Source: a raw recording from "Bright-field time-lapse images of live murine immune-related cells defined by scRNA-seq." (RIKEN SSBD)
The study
Single live mouse cells were filmed, then isolated by an automated cell picker and profiled by single-cell RNA sequencing, which gave each cell its type. One set covers three cell lines (T cell, leukemia, hematopoietic progenitor), the other primary blood mononuclear cells (CD4+ T, CD8+ T and B cells).

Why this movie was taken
It is one of many recordings pairing a cell's label-free appearance over time with its sequenced type; it was not chosen for any event. The cell is from the T cell line, imaged in a mixture of the three lines (inferred from the file name). Greyscale bright field, Nikon Ti2-E, 20x, one focal plane; brightness is optical contrast and depends on focus, with no fluorescent marker. 30 frames, 1 min apart, 0 to 29 min. No treatment or control is recorded; medium, temperature and substrate are unknown. The field is a 32 x 32 µm crop, apparently re-centred on the cell in each frame, so travel across the dish cannot be read and surroundings may shift. Any other cell in view is of unknown type. Frames were enlarged 4x (bicubic, 0.08 µm per pixel as shown; original 0.32 µm), with fixed contrast and no averaging or dropped frames.

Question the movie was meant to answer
What do the shape, outline and internal texture of a single live T-line cell look like, and do they change over 29 minutes?

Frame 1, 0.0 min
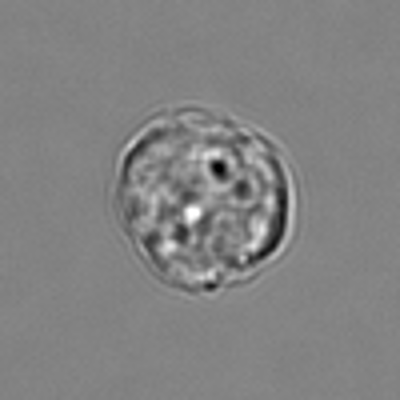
This is a single cell of a mouse T cell line, and the recording asks how much its shape and interior change over half an hour at rest, before sequencing. A T cell's outline is set by a thin actomyosin cortex under the plasma membrane, working against the pressure of the cytoplasm. Locally weakened cortex can bulge into blebs, while actin polymerisation pushes out ruffles or, when the cell polarises, a leading edge. Inside, a large nucleus normally leaves only a narrow cytoplasm for mitochondria, vesicles and lipid droplets.

At the start the cell is rounded and unpolarised, with no leading edge or uropod. It is about 14 µm across, larger than the 6–8 µm typical of resting blood T cells, as expected of a proliferating line. Its boundary is continuous, which fits an intact membrane, but low shallow bulges lie along two opposite margins, probably small blebs or ruffles. The interior is coarsely granular, with two dark, ringed bodies and a bright spot that are probably vesicles or lipid droplets at different focal heights. No nuclear border can be identified with confidence, nor any cleavage furrow. One frame cannot tell whether the bulges are active, or whether the granularity reflects healthy growth or stress.

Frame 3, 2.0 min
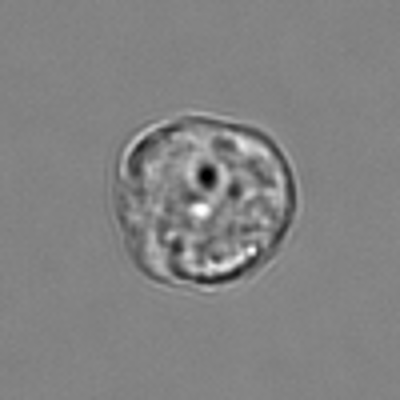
The cell is remodelling its surface from minute to minute, so at least some of the bulges seen at the start are active. By 1 min the first bulges have smoothed out and the body tapers on one side. By 2 min a broad, shallow lobe lies along the flank beside that narrow end, paler and less granular than the body, with a dark curved edge partly separating them. This pattern suggests a bleb: cytosol probably pushed out membrane where the cortex weakened or detached, leaving larger organelles behind. In other cells, blebs expand within seconds and retract over about a minute, so these frames could miss much of a cycle. An actin-driven ruffle, or a roll bringing another face into focus, remains possible.

The two dark bodies keep their spacing, while the bright spot ends about 1.5 µm closer to the larger one. That could be organelle movement or rotation in depth. Overall diameter stays near 14 µm, with no sustained polarity or sign of rupture.

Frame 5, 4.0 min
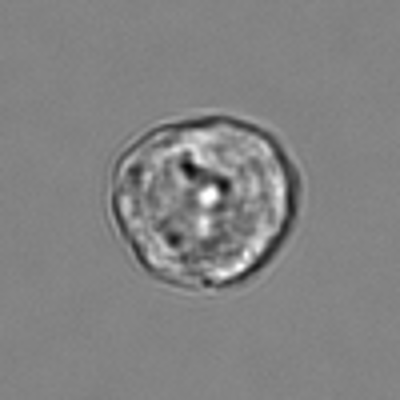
The cell produces another round of surface lobes and then settles back to a nearly smooth outline, so these are short-lived protrusions rather than growing polarity. At 3 min several broad lobes are separated by shallow clefts. The flank lobe has become granular and has a darker edge, and by 4 min it has merged into the contour, leaving a small dark nick where it met the body. Its outer margin hardly moves inward. The cell therefore seems to have absorbed the lobe as the clefts filled, perhaps because organelles flowed in and the cortex re-formed beneath the membrane, rather than pulling it straight back. Focus alone could also darken the edge, and a ruffle or a roll remains possible.

Inside, the large dark body loses its round shape and appears joined to a neighbour, while the bright spot now lies beside that neighbour and a fainter one appears nearby. Vesicle movement or rotation in depth would explain this; fusion cannot be claimed. The diameter is still about 14 µm.

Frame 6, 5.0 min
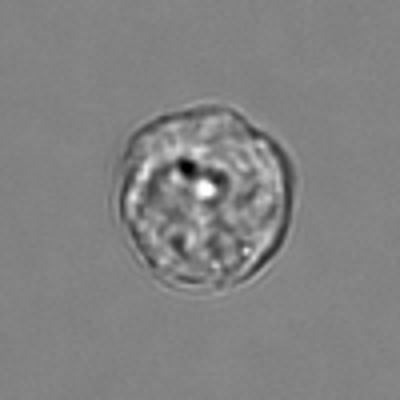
The cell has started another protrusion, now on the side opposite the dark nick left by the last lobe, so its cortex yields at different sites rather than at one fixed front. A broad, low cap rises just under 1 µm beyond the former margin, while the large dark body beneath it hardly moves. A shallow notch marks one edge of the cap and a soft shoulder the other. The cell also narrows across the other axis by about 1 µm, so cortical contraction there may be pushing cytoplasm into the cap. The cap already looks finely granular, so this could be a bleb filled within the minute, an actin-driven bulge, or a roll. The old nick has faded, consistent with that site smoothing over.

The large dark body is compact again and its link to the neighbour is weaker, which argues against fusion. The main bright spot stays beside the neighbour, while the fainter spot is lost, probably through movement in depth.

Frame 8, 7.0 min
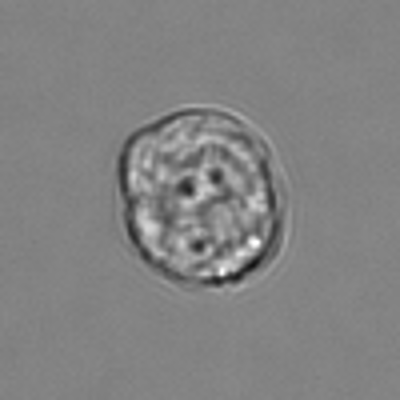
The cell appears to go through a bleb cycle at the pole opposite the recent cap, and this time it probably pulls the protrusion back. By 6 min the cap has blended into the contour, while a pale, granule-poor lobe bulges from the opposite pole behind a dark, granular boundary. The cell lengthens to about 15 µm, then shortens to about 14 µm by 7 min as the lobe vanishes and leaves a dark, crumpled margin. In other cells, a cortex re-forms inside the bleb and is drawn back over 1–2 min with the membrane attached, which can wrinkle it (PMC4632591); that would fit this edge. New shallow indentations along one flank now set off a broad bulge.

The axis of the two central dark bodies turns by roughly 40° with little change in spacing. A third dark body nearer the crumpled pole shifts in the same sense, but the lines joining it to that pair turn by only about 20°, and it comes about 1.4 µm closer to the large body. Turning in the plane combined with some tilt in depth, of the contents or the whole cell, would explain this and could account for some outline changes. The central bright spot disappears after 6 min, most likely out of focus; release from the cell is not seen.

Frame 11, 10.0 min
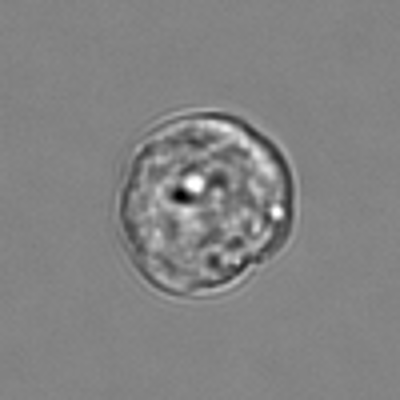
The cell keeps reshaping, but its active side shifts: one flank relaxes while a new lobe expands beside the crumpled pole. By 10 min the old flank's indentations have smoothed out. Next to the folds, the margin juts out as a blunt corner at 9 min and becomes a broad lobe at 10 min, bounded by a sharp notch with a granule-poor strip just inside. The cell widens by about 1 µm across this axis. Probably the cortex yielded beside a freshly contracted patch, though a ruffle or roll could look similar.

The bright granule near the folds travels about 3 µm along the margin toward the lobe, roughly 35° around the cell's centre. The dark bodies turn in the same sense but less: the lines from the central pair to the third body turn by 12–15°, and the pair's own axis barely turns. Rigid in-plane rotation therefore fits poorly; cortical or cytoplasmic flow, or a partial roll, fits better.

A bright spot reappears against the large dark body, changing sides between 8 and 10 min. This supports the earlier reading of lost focus rather than release, although its identity across the gap is not certain.

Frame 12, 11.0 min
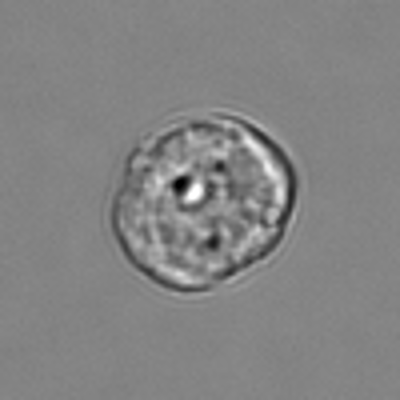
The cell gives up the lobe beside the folded pole and pushes out new ones on the opposite flank, so active cortex again moves around the periphery instead of settling into a front. The notch and granule-poor strip disappear, leaving a straighter, dark margin, as expected if the lobe was drawn in or filled. On the far flank a small, pale bulge and a broader lobe now rise on either side of a shallow indentation, and the cell widens by almost 1 µm. Contraction in one place could have pushed cytoplasm into weaker cortex elsewhere, although a partial roll could also hide one lobe and reveal another.

All three dark bodies shift together by about 1–1.5 µm, the central pair without turning its axis, while the bright spot beside the larger one moves about 0.8 µm the opposite way. Rigid in-plane rotation therefore does not explain this. Because the dark bodies move as a group, a slight roll with the bright spot at a different depth fits better than independent organelle movement. The bright granule at the margin is lost or reduced to a paler spot nearby, probably by leaving focus.

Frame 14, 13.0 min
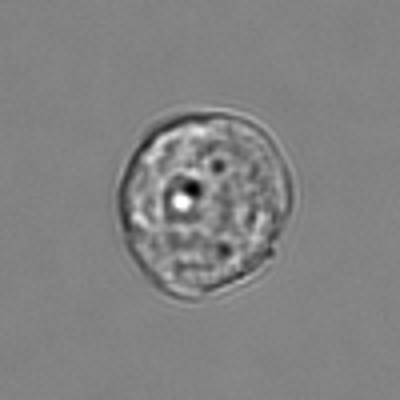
The cell lets its latest lobes subside while its contents probably rock in depth, the dark bodies moving one way and the bright spot the other. By 12 min the two far-flank bulges and their indentation have given way to a smooth margin, and the pole beside the folds briefly becomes rippled. By 13 min that rippling has smoothed out too and the cell is about 0.7 µm longer and narrower. The margin at the old fold site stays dark and now ends in a small nub, perhaps membrane gathered over contracted cortex; adhering debris is possible. That stretch has been dark and, on and off, rippled since 7 min, as would fit a site holding excess membrane while other lobes come and go.

The bright spot ends about 100° further round the large dark body, their spacing widening to roughly 2.3 µm at 12 min and then closing to 1.4 µm. This is not an isolated pair tumbling: from 12 to 13 min all three dark bodies shift together by about 0.6–1.1 µm, while the bright spot moves about 0.7 µm the opposite way. A slight roll, with the spot at a different depth from the dark bodies, would carry them past each other like this. Opposed cytoplasmic flow remains possible.

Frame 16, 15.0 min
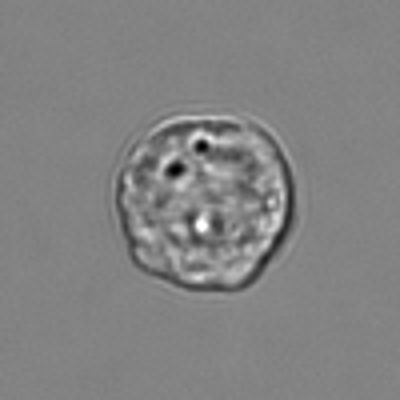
The cell, or its contents, probably rolls in depth while the surface is remodelled. By 14 min the nub is gone and the cell is nearly round, about 1 µm shorter. By 15 min the folds give way to a smooth, straight margin, and the adjoining pole flattens between two blunt corners. The folds may have been absorbed as the cortex relaxed, or turned away from focus.

Between 14 and 15 min all three dark bodies move about 1.4–1.6 µm together toward the far pole, keeping their arrangement, while the bright spot moves about as far the opposite way, ending nearly 5 µm from the larger body and close to the third. Small refractile bodies can look dark on one side of focus and bright on the other, so opposite travel fits vesicles or droplets on opposite faces of a rolling body. Opposed cytoplasmic flow is possible. The movement repeats the 11–13 min rocking on a larger scale.

The triangle of dark bodies has also turned in the plane by roughly 50–65° in one sense since the first minutes while staying almost the same shape. The contents are therefore probably carried round as a block, slowly, as well as rocked.

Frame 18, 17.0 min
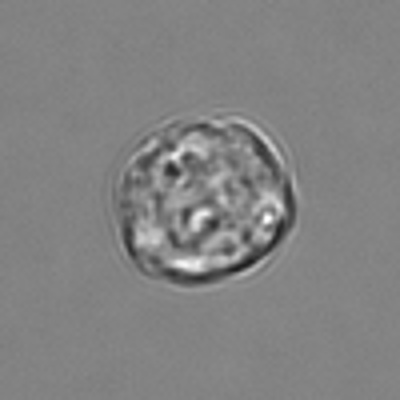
The cell trades its two blunt corners for new contours within a minute or two, so the cortex still relaxes and contracts in changing places without setting up a front. At 16 min shallow hollows appear on opposite flanks. By 17 min the formerly flattened pole is a smooth, thick-edged curve, and a small point juts from one flank, probably where a contracted and a bulging stretch meet. The cell is about 0.5 µm shorter.

Inside, the large dark body stays near the margin, but its partner fades and their spacing shrinks from about 2.8 to 1.7 µm. The bright spot moves about 1.3 µm past a dark body, probably the third one, which shifts slightly the other way, so the two swap sides. By 17 min both have moved back and the spot is a weak crescent, while a ringed granule brightens near the point. These vesicles or droplets are probably changing depth. Because the bright spot and its dark companion reverse together in opposite directions, the roll suggested at 15 min did not simply continue; rocking or opposed cytoplasmic flow fits better. A focus shift could add to the fading.

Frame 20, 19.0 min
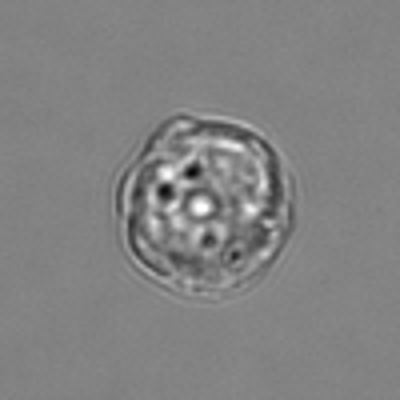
The cell goes from a calm, nearly round state to blebbing at several sites within a minute. At 18 min it is a smooth disc about 13.3 µm across, and the point from 17 min is gone. By 19 min a notched lobe juts out near the dark bodies, and thin, pale, granule-poor rims lie outside a dark inner boundary along other stretches of the margin. The cell is now nearly 1 µm longer along one axis. Membrane has probably lifted from the cortex at these sites, letting in cytosol but few organelles. Ruffles, or a focus shift doubling the edge, could look similar.

The large dark body and bright spot approach each other, from about 4.3 to 3.2 µm, reversing their 15 min separation, and the dark pair reopens to 2.7 µm as the faded partner returns. The bright spot's dark companion, probably the third dark body, moves the same way as that pair and draws away from the spot, from about 1.4 µm at 18 min to 2.7 µm. All the dark bodies thus move against the spot again, which supports backward rocking of the contents and shows that the partner was not lost. Another small dark body stands out near the opposite margin, probably entering focus rather than newly formed.

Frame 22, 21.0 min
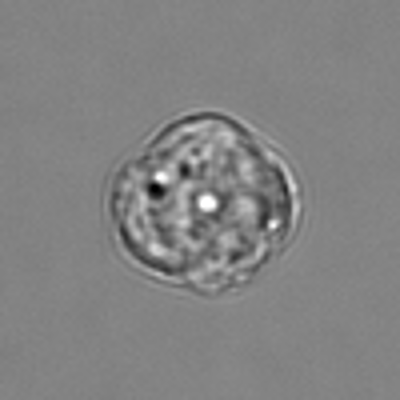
The cell carries its burst of surface activity into broader, longer-lived lobes, still without choosing a front. The small notched lobe near the dark bodies has widened into a dome by 20 min, and its crest shifts along the margin by 21 min. The thin rims seen earlier largely merge into the contour, probably as organelles entered blebs and cortex re-formed beneath them, although refocusing could contribute. A deep notch opens on the opposite side at 20 min, then becomes shallower within a minute, leaving a crumpled, granular margin that suggests gathered membrane. Shallow waists between lobes give the cell a rounded, four-cornered shape about 14–14.5 µm across.

The large dark body and bright spot separate again, from about 3.1 to 4.2 µm, and the dark pair, hard to resolve at 20 min, is about 2.8 µm apart at 21 min, much as before. This favours small rocking of the contents over a sustained roll, though local flow remains possible. The third dark body and the small one near the margin fade, as expected if they move out of the focal plane.

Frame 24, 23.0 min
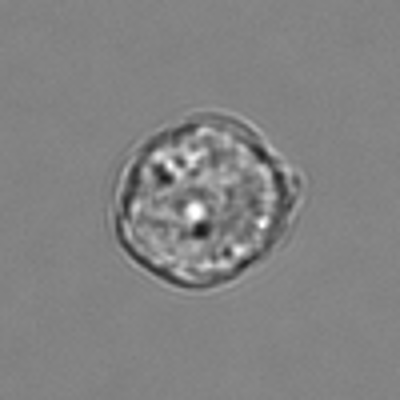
The cell draws in its broad lobes and rounds up, then raises a new, smaller set of protrusions elsewhere. By 22 min the crumpled margin has smoothed and the waists have largely filled, so those folds were absorbed or turned out of focus. At 23 min a low, pale cap and a pointed bulge, roughly 1 µm high, stand outside a thick, nearly continuous dark boundary. Two neighbouring blebs over a remaining cortical layer would look like this, although the bulge already holds a dark granule; ruffles or a focus change could double the edge.

The large dark body and the bright spot again shift in opposite directions, each by a little over 1 µm since 21 min. The dark pair closes from about 2.7 to 1.8 µm and its larger body loses its compact shape, while a dark body, probably the third one, sharpens about 1.6 µm from the bright spot. Rocking of the contents fits this best, with local flow still possible. Granules now lie mostly around a more even central area, possibly the nucleus, but no nuclear border is resolved.

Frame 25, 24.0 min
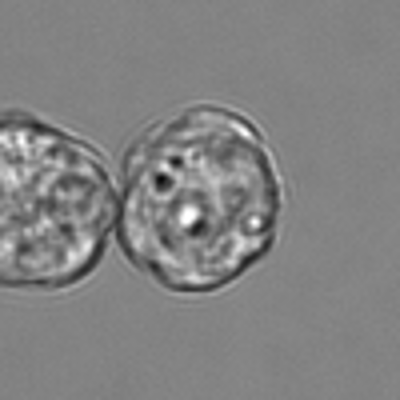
The T-line cell now touches another cell, most likely because the two drifted together rather than because either crawled. The dark pair and bright spot keep their arrangement, so this is the same cell. The neighbour, of unknown type, had been beyond the roughly 9 µm of clear medium on that side, so they closed at least that distance within a minute. Immune cells can crawl at over 10 µm/min (PMC11520405), so speed alone does not decide it, but neither cell shows a clear leading edge. The neighbour is full-sized and ours has not shrunk, which rules out division as its source. The contact is narrow and both margins remain distinct, with no broad flattened interface like an immune synapse.

Meanwhile the cell draws in or absorbs the pointed bulge, raises a pale lobe next to the contact, and deepens indentations at the opposite pole from the cap. Blebbing preceded contact, so contact need not be the cause. The dark bodies sharpen and the bright spot closes from about 1.6 to 1.3 µm from its dark companion, probably through rocking or a focus change.

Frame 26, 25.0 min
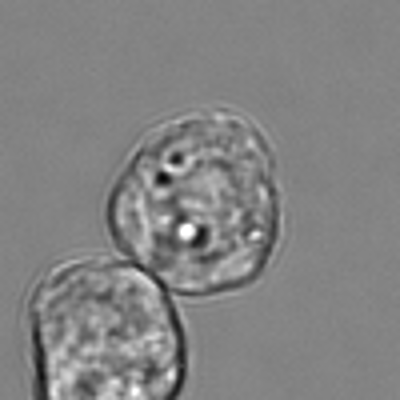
The touching pair rearranges without locking in place, so the contact looks weak or passive. The neighbour, probably the same cell, now meets our cell about 50° further round its margin, although the dark pair keeps its axis. The neighbour therefore swung around the T-line cell, by sliding or by detaching and touching again; neither route can be seen at one frame per minute. Drift or rolling still fits better than crawling. The contact has lengthened to roughly 4 µm, and our margin follows the neighbour's curve, as soft cells pressed together would, although partial overlap in depth could look the same.

The T-line cell meanwhile widens by nearly 1 µm where the contact used to be, with a paler crescent inside that margin, probably a bleb or relaxed cortex. The indentations at the pole opposite the cap have filled.

Inside, the bright spot, its dark companion and the marginal bright granule all shift about 1 µm the same way while the dark pair hardly moves. This time the companion moves with the spot rather than against it, so simple rocking or in-plane rotation fits less well. Local displacement of one part of the cytoplasm, perhaps as the cell deforms against its neighbour, is more likely.

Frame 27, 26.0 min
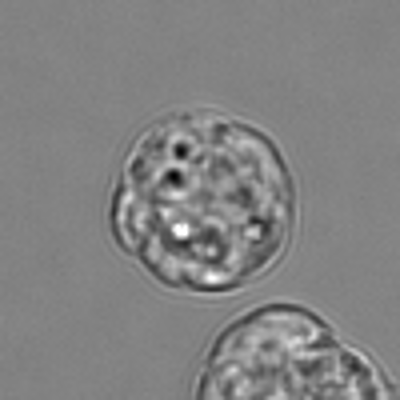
The touching pair comes apart within a minute, which strengthens the reading of a weak, passive contact. About 2 µm of clear medium now lies between the T-line cell and its neighbour, with no tether visible. If the neighbour is the same cell, it sits about 60° further round; drift of either cell would explain this, and letting go and touching again becomes plausible for the earlier shift too. The neighbour is itself lobed, with a broad dome set off by a sharp notch, so it too is probably remodelling its surface.

The T-line cell's contact margin no longer follows the neighbour's curve, as expected of a soft cell released from contact. The pale crescent beside it has become a distinct lobe about 1 µm high, notched at both ends, probably a bleb over weakened cortex. A second small notch marks the margin facing the gap. The body is rounder, about 14.5 µm across.

The dark pair turns by roughly 20° while the bright spot and marginal granule barely move. The spot's dark companion gives way to a ringed granule, so local movement or a change in depth fits better than whole-cell rotation.

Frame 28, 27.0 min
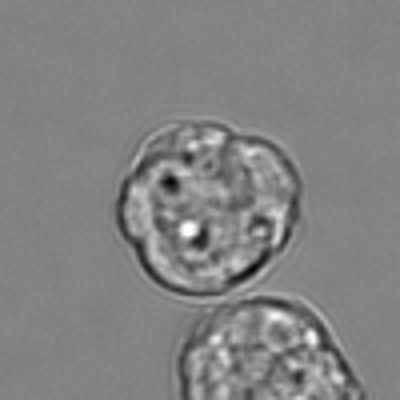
The cell breaks its rounded outline into lobes again, and this time contraction may do as much of the shaping as outward bulging. A broad, partly granular lobe about 8 µm across now lies over the dark pair, set off by a notch and an inner dark arc. Yet the cell is roughly 0.7 µm shorter along that axis and no wider, so the cortex probably tightened at the clefts while the membrane between them bulged. A roll or overlapping folds could look similar. The neighbouring lobe, which appeared during contact, flattens into a pale, granule-poor band, consistent with a subsiding bleb.

The margin facing the neighbour loses its small notch and smooths out. The gap narrows to perhaps 1–1.5 µm without clear renewed contact, so the new lobe, on the far side, needs no contact to explain it.

Inside, one member of the dark pair fades at the base of the new lobe while the other stays sharp. The bright spot regains a dark companion about 1.3 µm away as the ringed granule disappears, again fitting movement in depth.

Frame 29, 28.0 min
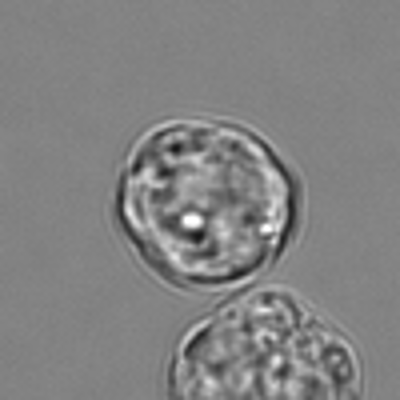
The T-line cell lets its lobes subside within a minute and returns to a nearly smooth outline, so the clefts from 27 min were brief contractions or folds rather than lasting furrows. The broad lobe over the dark pair merges into the contour while the cell becomes about 0.7 µm shorter and no wider. Drawing the lobe in under renewed cortical tension fits better than filling it outward, though a roll could also hide it. Faint outer edges remain along two flanks, either thin blebs or defocus.

The neighbour, whose type is unknown, was notched at 26 min and smoother at 27 min, and now raises a granular lobe toward our cell. Repeated surface bulging is therefore not peculiar to this one. The gap narrows to about 1 µm or less, but contact is not resolved.

Inside, the bright spot and marginal granule both brighten while the sharp dark body breaks into less compact patches. A shared change in depth or focus explains this better than organelle remodelling. The spot and its dark companion stay about 1.3 µm apart.

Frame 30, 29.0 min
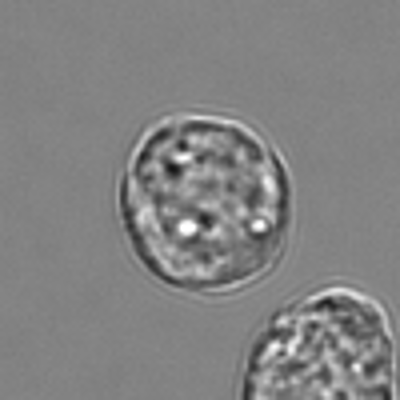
The T-line cell ends the recording rounded and unpolarised, relaxing into a slightly different oval. It narrows by about 1 µm and lengthens by somewhat less across the other axis, as expected if cortical tension shifts around a nearly constant volume. The faint outer edges from 28 min have mostly gone, so subsiding thin blebs or a focus change would fit. Only small steps in the margin remain on two flanks, and a smooth, granule-poor patch lies inside the margin facing the neighbour.

The neighbour loses its granular lobe, now shows a smoother dome, and sits roughly 3 µm away, so no lasting adhesion formed.

Inside, the dark pair sharpens again with a bright body between its members. The spot's dark companion swings to another side of it, moving about 1.5 µm while the spot moves about 0.7 µm the opposite way and the dark pair goes with the companion. That is the same counter-movement as before, so rocking in depth still explains it best.

Over 29 minutes, the cell repeatedly makes and loses lobes without rupture, division or a stable front. Its cause, whether normal cortical activity or mild stress, remains open.

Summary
The T-line cell behaves as a soft, pressurised body whose cortex, presumably actomyosin, yields and tightens at changing sites. It starts rounded with shallow bulges, and a pale flank lobe at 2 min merges into the contour by 4 min. A cap at 5 min and an opposite lobe at 6 min follow, the latter leaving a dark, folded margin by 7 min. Activity shifts beside those folds at 10 min and to the far flank at 11 min, and the folds disappear by 15 min. After a calm disc at 18 min, lobes return at several sites at 19–21 min, at 23 min, and at 27 min, subsiding each time. Inside, three dark bodies, probably vesicles or droplets, move largely as a group. They turn in the plane by roughly 50–65° over the first 15 min, then mostly hold their orientation, apart from a further turn of the closer pair late on. Minute by minute they shift against a bright spot, as expected if the contents rock in depth. Another cell touches it at 24–25 min and separates by 26 min. The T-line cell ends rounded and unpolarised, without visible division or rupture.

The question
The movie answers this partly. The outline clearly changes: the cell stays roughly 13–15 µm across and near-round, while low lobes, notches and folds come and go within one to a few minutes (compare 0, 10, 17, 25 and 29 min, and 18 with 19 min). No stable front forms. The interior is coarsely granular, with three recurring dark bodies and a bright spot whose arrangement and contrast vary. Much of that variation fits turning and rocking of lasting contents; whether the texture itself changes is unresolved, because one focal plane cannot separate organelle movement from rolling or defocus. Blebs and ruffles also cannot be told apart, no nuclear border is identified, and one cell cannot show what is typical of the line.

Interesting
1. The cell's lobes keep changing sites, although one stretch of margin is dark and, on and off, rippled from about 7 to 14 min. Local contraction may push cytoplasm into weaker cortex elsewhere. The changing sites are fairly certain, the mechanism is not. Two other T-line recordings and one progenitor recording in the dataset also show changing, lobed or cornered outlines, so this behaviour is not unique to this cell. Second-scale imaging with membrane and F-actin labels, with and without myosin or ROCK inhibition, would test it.

2. The dark bodies and bright spot move in opposite directions in 13 of the 15 one-minute steps where both clearly shift, most strongly at 14–15 min. They may lie on opposite faces of a rocking cell, or ride opposed flows; I am moderately confident in rocking. Fast z-stacks with nuclear, lipid-droplet and lysosome dyes would separate these and identify the bodies.

3. The cell meets a neighbour but does not stay attached, and the neighbour also shows brief lobes, at 26 and 28 min. Weak adhesion is likely for this encounter; a shared medium or handling stress driving both cells' bulging is speculative. Wider, uncropped recordings with viability dyes, across controlled media and temperatures, would test both.

